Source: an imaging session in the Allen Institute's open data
# Cells that fire between the pictures: upper visual cortex in a running mouse

Excitatory neurons in primary visual cortex are expected to fire when there is something to see. In this patch of cortex, two cells produced half of all the activity detected during an hour of flashed pictures. One behaved as expected, answering a single picture almost without fail. The other was silenced by every picture. It fired when the screen was blank and the mouse was running, and it fired hardest when a picture failed to arrive.

That second cell belongs to a small set of excitatory neurons whose activity builds up between pictures, a pattern better known from inhibitory cells. Their firing looks like anticipation of the next picture, and their silence after a picture changes looks like a signal of that change. The session suggests plainer causes for much of both: the time since the last picture, and the movement of the legs. The legs also reveal that this mouse, which scored poorly, saw many of the changes it was scored as missing.

## The circuit and the experiment

The cells lie 175 micrometres deep, in layer 2/3 of primary visual cortex. Excitatory neurons in this layer combine visual input from layer 4 with feedback from other areas and with signals about movement. Several kinds of inhibitory cell regulate them. Somatostatin cells inhibit the excitatory neurons, and VIP cells (named for a peptide they contain) inhibit the somatostatin cells. Only excitatory neurons were genetically targeted here, so everything said below about inhibition is inference.

A 16-week-old female mouse, head-fixed on a running disc, watched a natural picture flash for 0.25 seconds, followed by 0.5 seconds of grey. The picture repeated until it changed to another of eight. Licking within 0.75 seconds of a change earned water. Premature licks restarted 59% of trials. On 161 occasions a flash was omitted. The mouse knew the pictures from 20 earlier sessions but had met omissions in only one. She ran for 94% of the task, and her average speed was 25 cm/s. Five minutes of steady grey came before and after the task, followed by ten showings of a 30-second film.

The calcium indicator GCaMP6f reported on 62 cells in a field about 350 by 400 micrometres. An "event" is a sudden rise in a cell's calcium, and "activity" is the summed size of such events. Isolated spikes often go undetected, so a quiet cell is not necessarily silent.

## Half of the activity falls on the blank screen

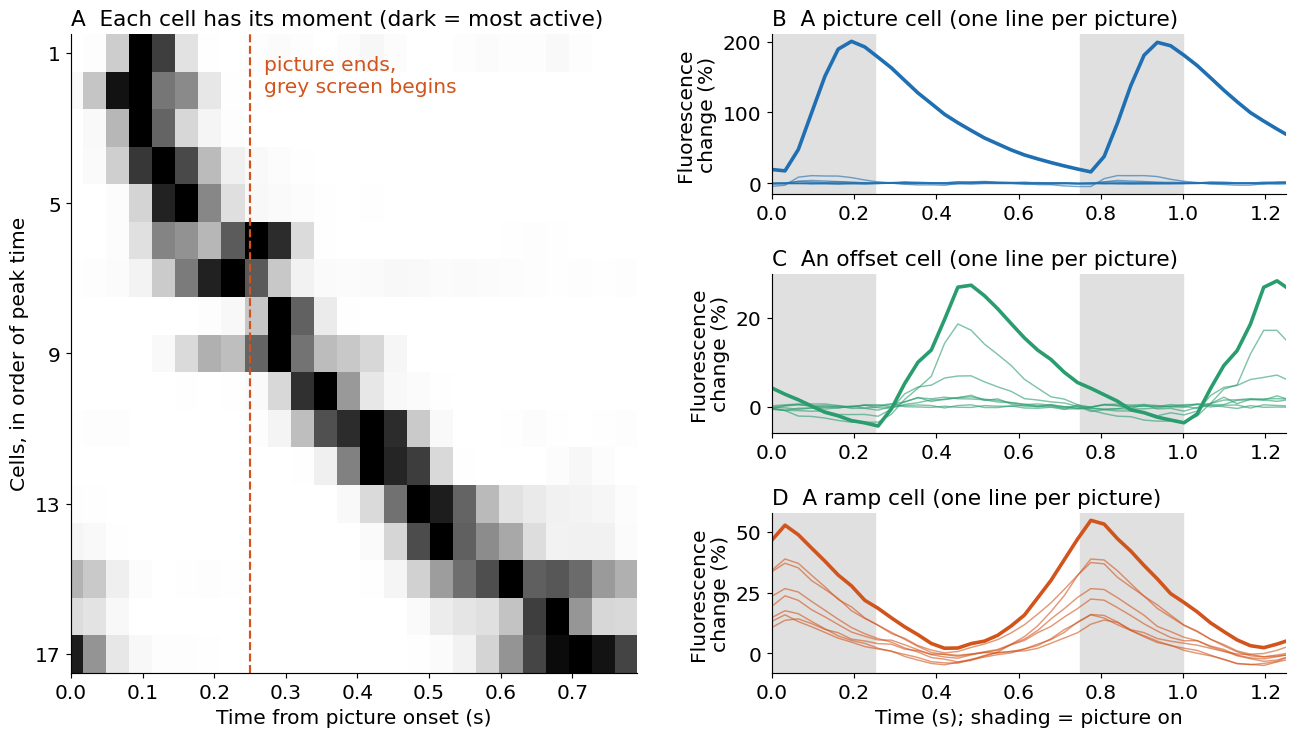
Forty cells showed some modulation by the flashes, but only 17 fired at least once a minute with a pattern that repeated well between halves of the data. These 17 supplied 89% of the activity. Each had its own moment in the cycle, and together those moments covered nearly all of it. Panel A shows each cell with its best picture, ordered on half of the flashes and drawn from the other half. The three names used below are convenient divisions of this continuum.

Nine picture cells peaked 0.10 to 0.29 seconds after a picture appeared, the latest two perhaps already answering its disappearance. Seven of the nine responded strongly to just one of the eight pictures. The strongest fired on 99% of the 675 flashes of its picture and tripled its brightness. Such dependability was exceptional: the median picture cell fired on 13% of the flashes of its best picture.

Four offset cells peaked at 0.36 to 0.52 seconds, after the picture had gone, and each favoured one or two pictures. Four ramp cells peaked later still, at 0.55 to 0.71 seconds, and were less selective. The strongest ramp cell climbed until the next picture arrived, then lost 97% of its activity within a tenth of a second.

In all, 48% of activity fell in the stretch beginning 0.1 seconds after a picture ended, which makes up 60% of the cycle. Without the two dominant cells the share was 56%. This late firing was informative. Events during the grey gap identified the preceding picture on 35% of held-out flashes, against 39% for events during the picture and 12.5% by chance. The information faded to 22% in the last quarter second of the gap, and during an omission it was not reliably above chance.

The circuit therefore carries a brief trace of the last picture, in cells largely different from those that first responded. Other work has found a delayed, stimulus-specific depolarisation in mouse visual cortex, but only after flashes shorter than these (Funayama et al., 2015, PLoS Biology). The offset cells may simply respond to the local change in brightness when a picture vanishes. The later cells may be rebounding from inhibition.

## The cells that report a missing picture are cells that like grey

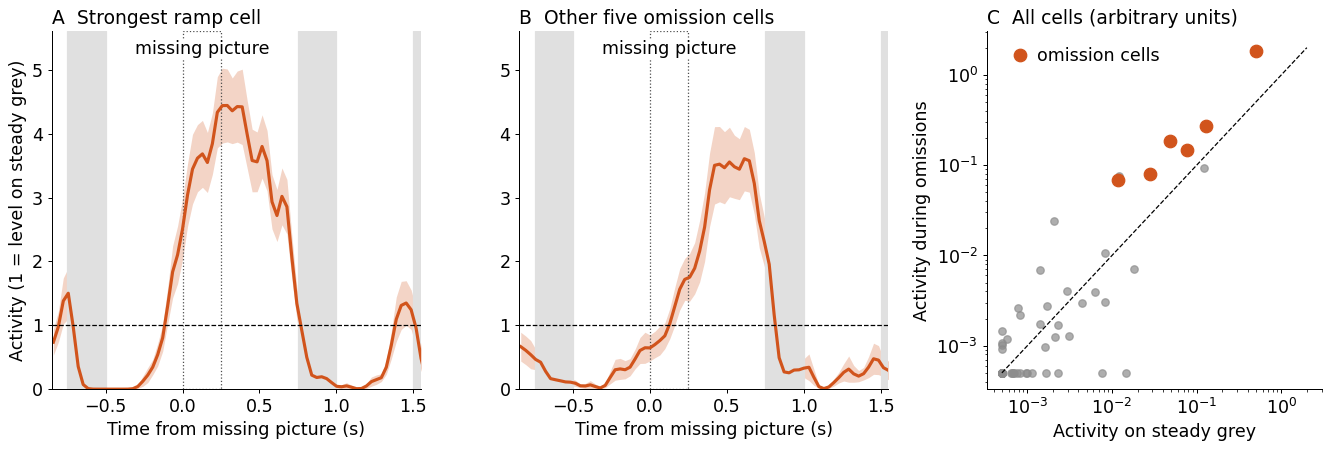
An omission stretches the grey gap from 0.5 to 1.25 seconds (shading marks the pictures). Six cells, about one in ten, reliably fired more during it, and about as many again showed only a faint rise in fluorescence. Three of the six were ramp cells, and three fired little in ordinary gaps. The population was 2.2 times as active during omissions as its task average, but the strongest ramp cell alone supplied 65% of that activity. The rest, taken together, were no more active than usual.

It is tempting to call this an error signal, a report that a prediction failed. Three observations favour a simpler account. First, all six cells ranked among the ten most active on the steady grey screen, when no picture was due. Five were already among the top seven before the task began. Second, the strongest cell had reached half its peak by the time the picture should have appeared, so its rise began before anything had gone wrong. The other five reached half their peaks later, 0.7 to 0.9 seconds after the last picture ended, which fits either account.

Third, the strongest cell's omission response depended on which picture had come before, over a 3.6-fold range. Pictures that left a large ordinary ramp also left a large omission response (correlation 0.88 across the eight). The other five cells showed no clear dependence. The six did not rise and fall together from one omission to the next (mean correlation −0.01), but few cells here shared fluctuations, so a common drive remains possible.

One result goes against a mere return to rest. During omissions the six cells were 1.9 to 5.8 times as active as on steady grey, and matching running speed did not remove the excess. Measured as plain fluorescence, the overshoot was smaller: 2.2-fold in the strongest cell and 0.9 to 1.8-fold in the others. The likeliest reading is that pictures suppress these cells, which then rebound past their resting level. A learned expectation could add to that rebound. Because the flash interval never varied, the session cannot separate the two.

## The ramp needs running

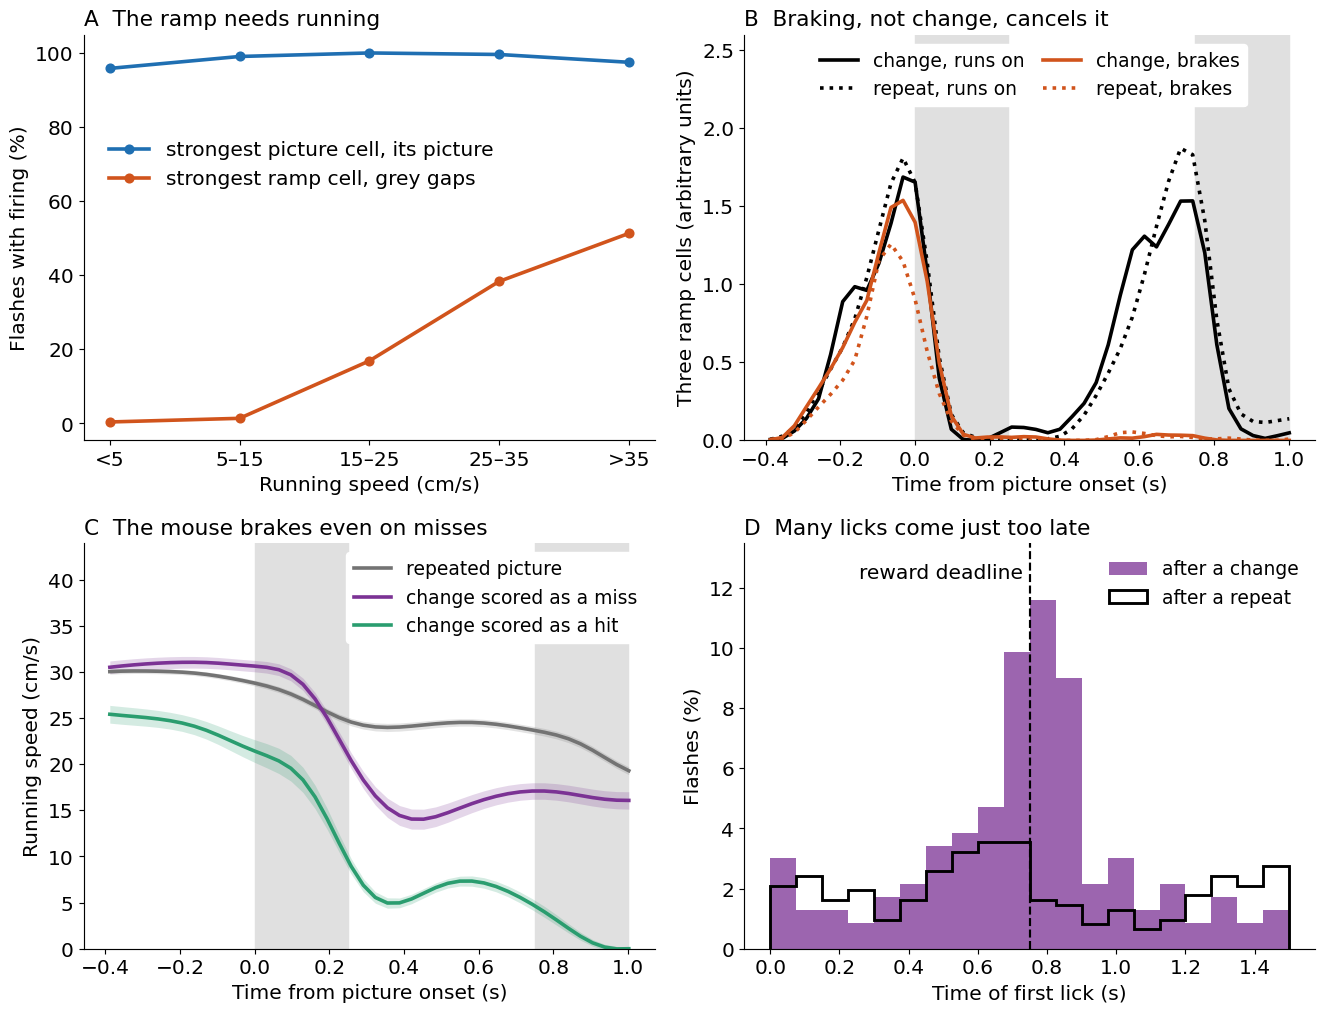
A blank screen was not enough for the strongest ramp cell. It fired in 0.4% of gaps when the mouse moved at under 5 cm/s, 17% at 15 to 25 cm/s, and 51% above 35 cm/s (panel A). Its omission response was about 40 times weaker below 15 cm/s than above. On steady grey its activity rose 16-fold from the slowest to the fastest speeds. The strongest picture cell, by contrast, fired on at least 96% of its flashes at every speed.

The speed effect remained after allowing for pupil size, eye position, licking, brain motion and time in the session. Nor did the tissue simply move out of focus when she stopped, since the brightness of quiet cells typically shifted by less than 1%.

This dependence creates a false change signal. Three ramp cells that favoured running usually fell silent in the gap after a picture change. But the mouse usually braked after a change, meaning that she at least halved her speed within about half a second. When she ran on through a change, the three cells fired as much as after a repeat. When she braked, their activity fell by 98%, whether the picture had changed or not (panel B). Their silence followed her action. Braking also cost the offset cells more than half their combined activity.

Not every grey-screen cell worked this way. The fourth ramp cell and one other omission cell were more active at low speeds.

Other work points to a mechanism. With familiar pictures, VIP cells ramp between flashes, shut off at picture onset and ramp further during omissions, whereas such ramps are rare in excitatory cells (Garrett et al., 2020, eLife). Running also enhances low-contrast responses specifically in VIP cells and layer 2/3 excitatory cells, while high contrast recruits somatostatin cells (Millman et al., 2020, eLife). A reasonable guess is that the ramp cells are excitatory neurons especially sensitive to this balance. Running on grey would release them from somatostatin inhibition, and each picture would restore it.

## The mouse saw more than her score shows

By the task's rules, the mouse failed. She earned water on 28% of 233 changes and made false responses on 32% of 34 sham changes, where the picture stayed the same. The far more numerous repeats at the same points in a trial drew a lick 20% of the time, so her timely licks were only modestly better than guesses. Yet when running, she braked after 66% of real changes, compared with 18% of those repeats and a similar share of sham changes. The extra slowing began about 0.2 seconds after the new picture appeared. She braked on 59% of the changes scored as misses (panel C above).

Her licks were often just late (panel D). On 79 of the 168 misses, the first lick came between 0.75 and 1.5 seconds, and 56 of those came within a quarter second of the deadline. That quarter second held the first lick after 24% of changes but only 4% of repeats. She generally slowed before licking, and slowing probably used up her time. Her median lick came at 0.7 seconds when running at 15 to 25 cm/s, and at 0.9 seconds above 35 cm/s, where only 4% of changes earned water. Below 15 cm/s, 67% did, but those successes were mostly luck: she was already stopping to lick, and licked after about three quarters of repeats too.

Lateness is not the whole story. Fast running also made any lick less likely, and braking ranged from 33% to 100% depending on the new picture. It rose from 49% of changes in the first ten minutes to 86% in the last ten, while braking at repeats rose from 13% to 30%. Still, the circuit described here belonged to an engaged animal, and her hits and misses are poor labels for seen and unseen.

## A change doubles the response, and a pause also boosts it

The first flash of a new picture evoked 2.0 times the population activity of later repeats of that picture (95% interval 1.7 to 2.2). The surrounding mesh of axons and dendrites, the neuropil, responded 2.8 times as strongly. It distinguished change from repeat by 0.1 seconds, before the legs did. The advantage was gone by the second flash, when the cells' response was 0.8 times the later level.

Unlike the ramp cells' silence, this boost did not depend on the mouse's action. It was 2.0-fold when she braked and 2.6-fold when she ran on, and it was absent when she braked at a repeat. For a given picture, the size of the neuropil response did not predict whether she would brake. This patch of cortex registered even the changes she ran through.

The picture did not have to be new. After an omission, the same old picture evoked 1.8 times the usual activity in the cells and 1.6 times in the neuropil. An extra 0.75 seconds of rest thus reproduced most of the change boost in the cells, but only about a third in the neuropil. The mouse was partly fooled too: she braked at 24% of these returning pictures, against 11% of comparable repeats.

These results fit adaptation that sets in after one flash and partly recovers within about a second. A model with synapses that weaken with use has been shown to solve this task and to make the same mistake after omissions (Hu et al., 2021, PLoS Computational Biology). Depressing synapses are a plausible cause here, although calcium signals cannot distinguish them from adaptation within the cells or earlier in the visual pathway.

## The quiet majority wakes for the film

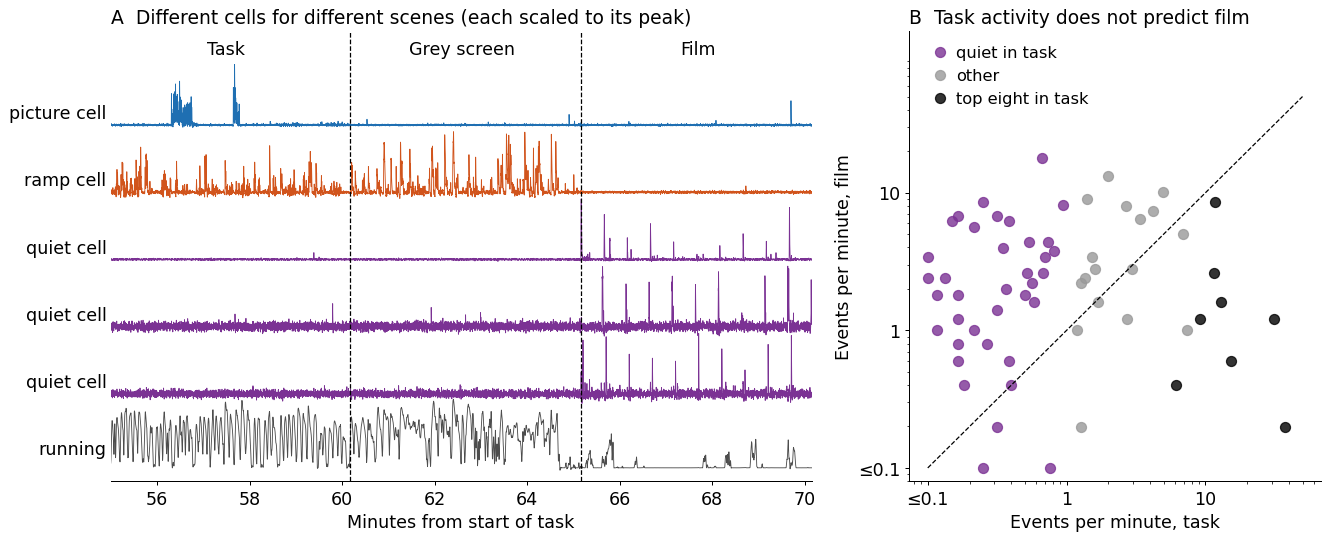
Thirty-seven of the 62 cells produced less than one event a minute during the task. Many were evidently capable of more. In the film, their mean rate rose from 0.37 to 3.2 events a minute. Thirteen of them responded at repeatable moments in the film, even after the surrounding neuropil signal was fully subtracted. Across the whole population, 21 cells met that standard. Cells had to be active to be found, so those quiet in both task and film are undercounted.

Meanwhile the eight cells that dominated the task fell to a tenth of their combined activity. A cell's event rate in the task said almost nothing about its rate in the film (rank correlation 0.09). Total activity was similar in the two conditions but more widely shared in the film, where the top two cells supplied 22% of it, compared with 51% in the task.

The mouse stopped running shortly before the film, which is enough to explain the loss of the running-dependent ramp cells. It does not fully explain the recruitment of the quiet ones. Comparing only moments when she stood still, they fired four times as often in the film as in the task, although standing still in the task often meant drinking.

The task's extreme concentration of activity is therefore not a fixed property of these cells. Nor is it peculiar to the eight pictures: on steady grey, with the mouse mostly running, two ramp cells supplied 61% of the activity. The film probably offers more features, including motion, that match narrowly tuned cells. Familiarity may also contribute, since familiar pictures evoke less activity than novel ones in this layer (Garrett et al., 2020).

## Cells that share a picture fluctuate weakly together

From flash to flash, the cells varied almost independently. Once each picture's average response was set aside, the mean correlation between cells was 0.01. Among the 17 dependable cells, pairs with the same best picture correlated at 0.06, against 0.006 for other pairs. The difference was well beyond shuffled pairings, although nearly all such pairs came from just two pictures.

Distance mattered little. Shared fluctuation showed no clear decline between 20 and 350 micrometres, and nearer cells had only marginally more similar picture preferences (rank correlation with distance −0.20). The six omission cells were no closer together than six cells picked at random. The most strongly coupled picture cells, 157 micrometres apart, correlated at 0.41 across flashes of their shared picture.

Such groups could reflect common input or mutual connections. Much of their coupling, however, had an outside source. Allowing for gaze, pupil, running, recent flashes and other measured factors halved the correlation between like-tuned cells to 0.03, and reduced that strong pair to 0.18. Gaze mattered most, probably because an eye movement shifts a picture's features for both cells at once. The evidence for tightly bound local assemblies is weak.

## What this patch of cortex appears to do

In this one mouse, layer 2/3 carried two kinds of message in alternation. During a picture, a few selective cells reported which picture it was and how recently they had been driven by it. Between pictures, other cells carried a fading trace of that picture, mixed with the time since it ended and the speed of running. A change boosted the first message, and an omission let the second grow.

These conclusions rest on few cells, and the fractions should not be taken as typical of the layer. A few of the 62, including one omission cell, may be dendrites passing through the field. The proposed circuit does make testable predictions. Silencing VIP cells should remove the running-dependent ramps while largely sparing the picture responses. And if rebound matters more than expectation, the ramp cells should overshoot after a single, unpredictable flash just as they do when a rhythm is broken.

